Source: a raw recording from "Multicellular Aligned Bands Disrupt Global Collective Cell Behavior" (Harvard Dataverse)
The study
The authors confine primary pig aortic valve interstitial cells to microcontact-printed circular collagen islands, nominally 400 µm across, on ~20 kPa polyacrylamide gels, and study their collective behaviour. Cell type is inferred from the paper; the files are unlabelled.

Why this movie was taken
It is one of several islands imaged daily with calcium depleted by 1 mM EDTA, a calcium chelator, from 24 or 48 h after seeding. This island is in the 48 h group (group from the authors' slides, dose from the paper). Addition is inferred to come just after frame 2, so frames 1-2 precede EDTA and frames 3-4 follow it. Untreated islands are a separate experiment. Grey is 20x phase contrast, with no fluorescent marker; 0.70 µm per pixel, field 694 µm. Four frames at one stage position: culture days 1, 2, 3 and 4 (0.0, 23.9, 47.1 and 70.8 h; day 1 is about 24 h after seeding). Single cells cannot be followed between frames. Focus, contrast and position vary between visits. Images were binned 2x2, background-evened, set to one fixed contrast and not registered.

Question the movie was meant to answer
How do cell coverage, shape and arrangement on the island compare across days, before and after calcium depletion?

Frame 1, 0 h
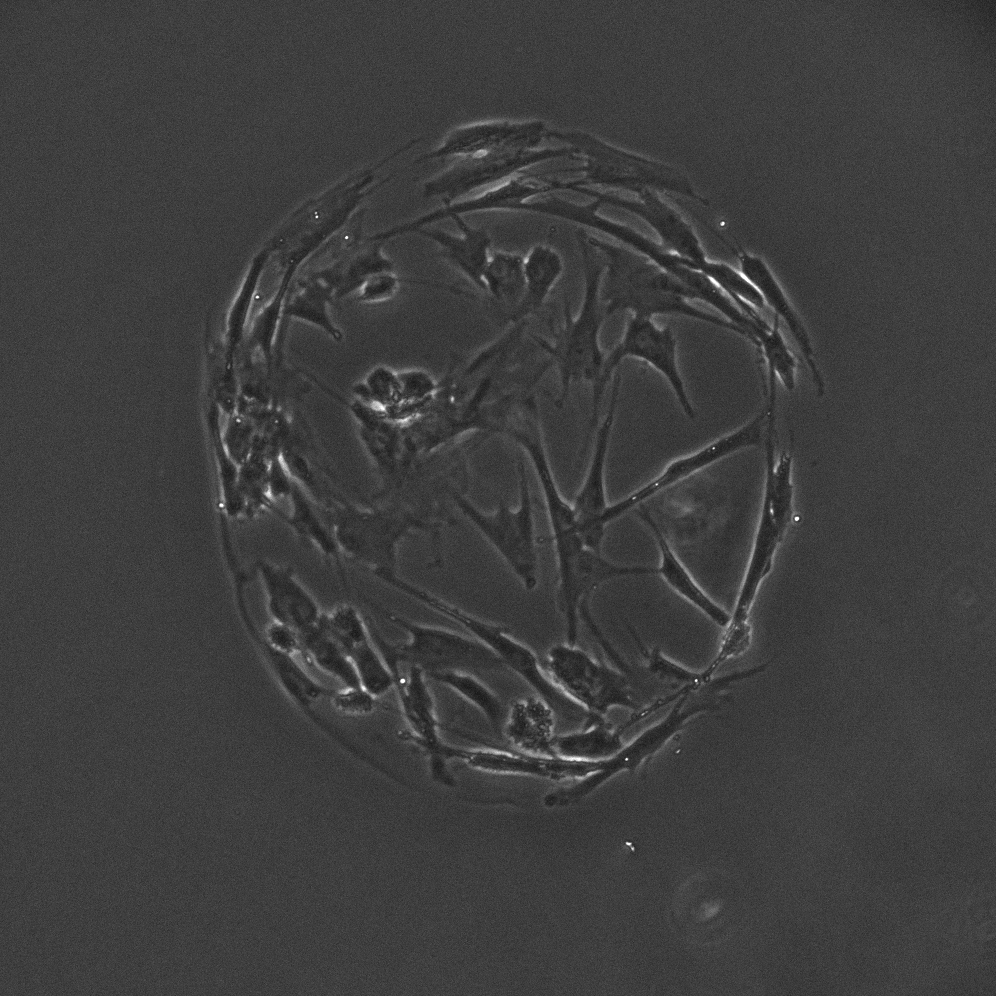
Valve interstitial cells are the fibroblast-like cells that maintain the aortic valve's matrix, and when activated they become contractile myofibroblasts. Here they can grip only a collagen disc, mainly through integrins, whose ligand binding needs divalent cations, while actomyosin pulls on the soft gel and cadherin junctions, which need extracellular calcium, can pass tension between neighbours. EDTA should weaken cadherin contacts first, but it also binds magnesium and can loosen integrin adhesion, so later changes will not by themselves separate the two.

About a day after seeding and before EDTA, the cells have attached and spread but have not closed a layer. Along the margin they are spindle-shaped and lie end to end, curving with the boundary, as expected where adhesive ligand runs out and cells turn along the edge. Inside, stellate and elongated cells point in many directions and send long processes across open collagen, several meeting at shared nodes. Their concave edges between anchor points suggest they are under tension, though phase contrast shows neither force nor junctions. Compact, granular cells sit singly or in clumps, mostly toward one side; they may be poorly spread, piled up or dying. Order is therefore strongest at the rim, with much of the interior still unoccupied.

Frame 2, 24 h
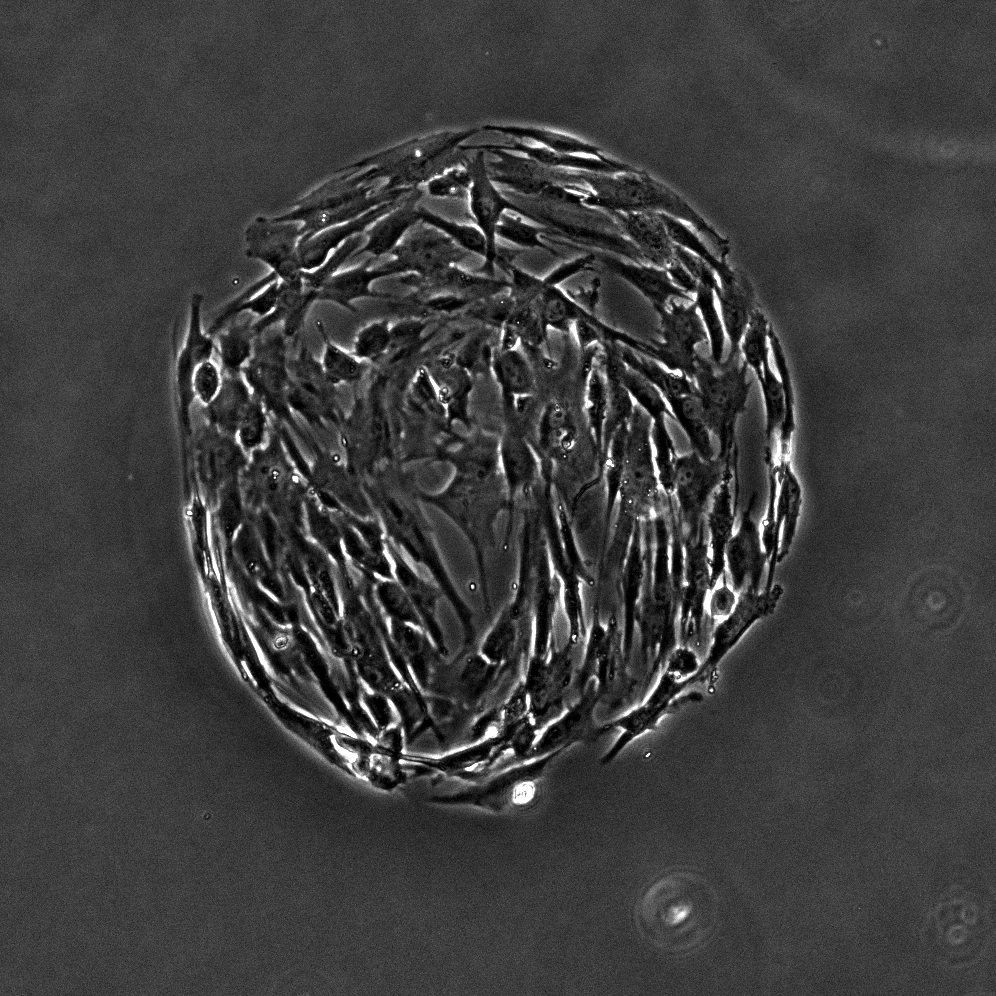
Still before EDTA, the cells have filled most of the island and begun to organise collectively. Many more spindle-shaped bodies now occupy the interior, cutting the open collagen from roughly a third of the disc to about a tenth, so division has probably added cells, helped by spreading and inward migration; daily frames cannot separate these. What remains open is slits plus a few cell-sized windows, the largest near the centre and in the upper interior. A couple of rounded, halo-ringed cells could be in mitosis or loosening.

The margin keeps its circumferential cells, but they do not form an unbroken belt. At the bottom rim the layer's edge is notched beside a granular cluster, and only thin processes and faintly spread cells span the inner side of the notch; another break lies farther round the lower rim. In the lower half the interior cells have packed side by side into two streams, one oblique and one nearly parallel to the island's midline, about 35 degrees apart, which converge toward the bottom rim. Crowded elongated cells in other cultures align by steric contact and mutual guidance, and junctional tension may add to this. Toward the centre and upper interior, orientation remains mixed.

The granular clumps are mostly no longer distinct. They may have spread, been overgrown or detached, so their earlier state stays unresolved. This dense, locally aligned but not fully closed layer, already broken in places at its rim, is the baseline for calcium depletion.

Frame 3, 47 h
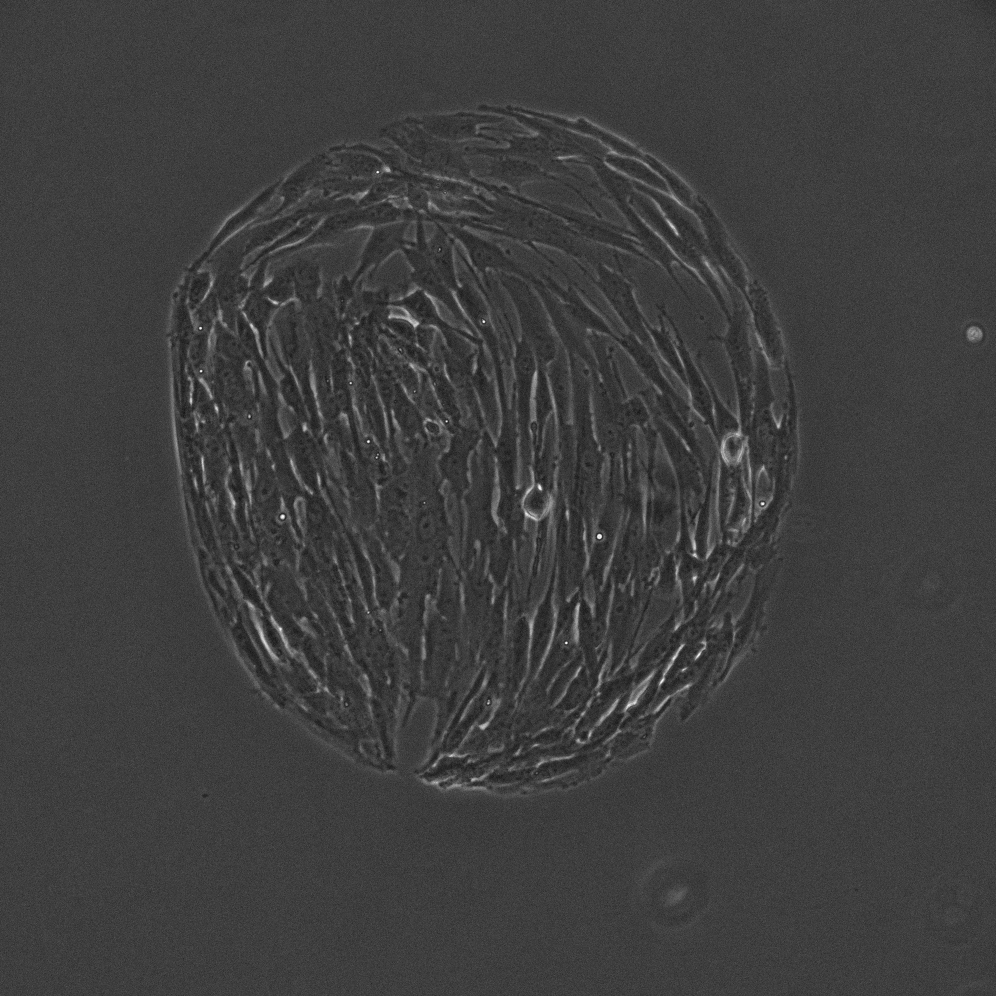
Roughly a day after the inferred EDTA addition, the cells remain spread and attached, and their order has extended rather than collapsed. The two lower streams have broadened into one field of slender, nearly parallel cells that runs through the centre and fans toward the lower rim, raising the core's alignment from about 0.5 to 0.8 on a scale where 1 is parallel, while the upper cells still arc along the margin. Integrin adhesion is therefore sufficient to hold most cells. Steric packing and contact guidance could sustain alignment with weakened cadherins, but standard media contain about 1.8 mM calcium, so junctions may be only partly impaired.

The central windows have mostly closed, probably through division and spreading, but the upper interior has not followed. An open patch of roughly 2,300 µm², larger than any single window the day before, lies inside the upper side margin, partly where cell bodies lay then, so cells have shifted, narrowed or left there. Two rounded cells may be dividing or detaching. At the bottom rim, the site that was notched and thinly bridged before EDTA is now a clean cleft about 20 µm wide and 50 µm deep, with cells stopping on either side. An existing weak spot has therefore widened, perhaps under tension, perhaps over poor collagen; EDTA need not be the cause. The duller halos may be focus or contrast, so they cannot establish flattening.

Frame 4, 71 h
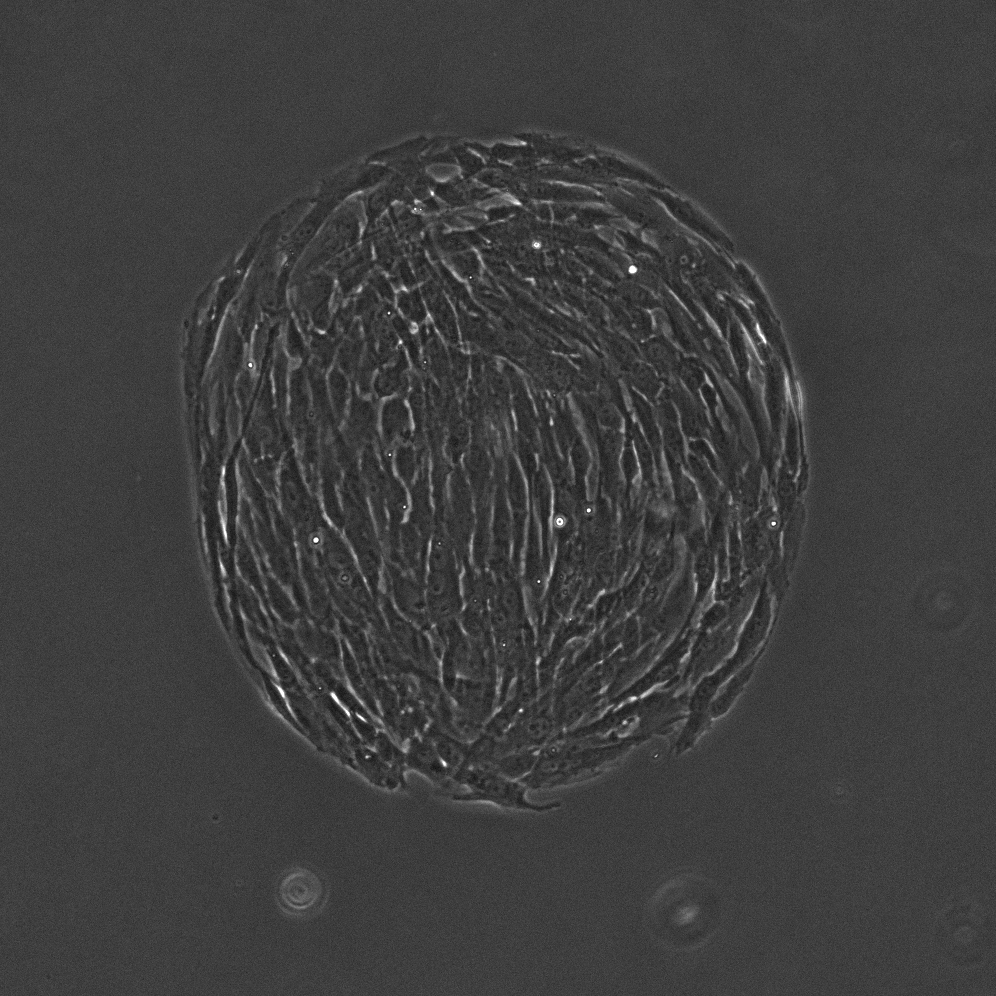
The cells have completed a nearly confluent layer about two days after the inferred EDTA addition, with no sign of general detachment or retraction. The large upper windows are now occupied and only a few per cent of the disc looks open, so division and spreading have probably continued while integrin adhesion held. The island's diameter is unchanged within 1%, at about 475 µm, arguing against bulk contraction.

Alignment in the core has levelled off rather than risen further. The central cells still run roughly parallel, and those at the sides bow along the margin, the lines drawing together toward the bottom rim and less cleanly near the top. Elongated cells confined in discs elsewhere can adopt such bipolar order, because cells that follow a circular edge must leave two orientation defects inside it [PMC8767198]. Cell shape has changed in the upper interior: among the spindles lie broader, shorter, polygonal bodies, and cell edges there run in more mixed directions. Crowding could shorten the cells, though weaker junctions or altered tension could too. Near the upper pole, bodies cross at angles, perhaps overlapping as crowding rises; myoblast sheets elsewhere stack crosswise at stationary defects [PMC10019763].

Cells now fill most of the bottom cleft, one sending a process beyond the rim, and only a notch remains at its mouth, in the place that was notched before EDTA. That gap was a local, repairable break, so it gives no sign of detachment spreading from it. The two rounded cells are no longer evident, having divided, respread or detached. Persistent order does not show cadherins are dispensable: junction loss was not measured, and untreated islands are needed for comparison.

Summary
Valve interstitial cells grip a collagen disc through integrins, pull with actomyosin and can share tension through calcium-dependent cadherins. At 0 h, stellate cells spanned open collagen while spindle-shaped cells curved along the rim, where adhesive ligand ends. By 24 h, the cells had filled most of the disc, and side-by-side packing had formed two interior streams converging on the lower rim, whose edge was already notched. Division probably contributed, alongside spreading and migration.

After the inferred EDTA addition, the cells stayed attached. By 47 h, the streams had merged into a broad parallel field, although a patch in the upper interior stood open and the notch at the lower rim had widened into a cleft. By 71 h, a nearly confluent layer filled most of that cleft: central cells were roughly parallel, side cells bowed along the boundary, and in the upper interior some cells were polygonal or crossed. Confinement and crowding probably guide this order. Adhesion sufficient for spreading clearly survived; the state of the cadherins and contractile tension was not measured.

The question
Open collagen fell from roughly a third of the disc (0 h) to about a tenth (24 h), slightly less (47 h) and a few per cent (71 h). Shapes went from mixed stellate, spindle and compact to predominantly elongated, with broader polygonal cells in the upper interior at 71 h. Rim alignment came first; interior alignment began before EDTA, rose to 47 h and then levelled off, roughly bipolar rather than concentric.

The movie answers the day-by-day comparison clearly in all four frames, but the effect of EDTA only partly. Frames 2 and 3 bracket its inferred addition and show no general retraction or loss of order. Not every treated island did as well. A neighbour in the same 48 h group behaved much like this one, but two 48 h islands from another set kept or gained windows or a cleft at the rim, and two islands treated from 24 h had thinned to separated cells by 71 h. Those islands differ in set, and the 24 h ones are smaller (about 360 against 480 µm), so the contrast suggests a cost of longer or earlier depletion without proving it. Time and rising density change together with treatment, so slowed or altered ordering could be hidden. Matched untreated islands and junction measurements are needed.

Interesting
1. The lower rim, where cell lines converge, was notched at 24 h, before EDTA, split into a cleft by 47 h and was mostly filled by 71 h, with a notch left in the same place. The neighbouring island also had a rim gap before EDTA. Stress may concentrate at this orientation defect, or the collagen print may be flawed there. The recurrence is clear, the cause uncertain. Traction microscopy with fluorescent collagen across many islands would test both.

2. Cells near the upper pole crossed at angles at 71 h, suggesting a second layer where alignments conflict. Myoblast sheets elsewhere stack crosswise at stationary orientation defects [PMC10019763]. Confidence is moderate to low, because phase contrast cannot resolve depth. Confocal stacks of nuclei and actin could establish layering; cadherin staining could show whether overlap accompanies weakened contacts.

3. Granular clumps, distinct at 0 h, were mostly indistinguishable at 24 h as the spread cells filled in. They could be late-spreading cells that joined the layer or dying cells that detached. Their loss from view is fairly certain, their fate unknown. Time-lapse imaging over the first two days with nuclear and death markers would distinguish these.

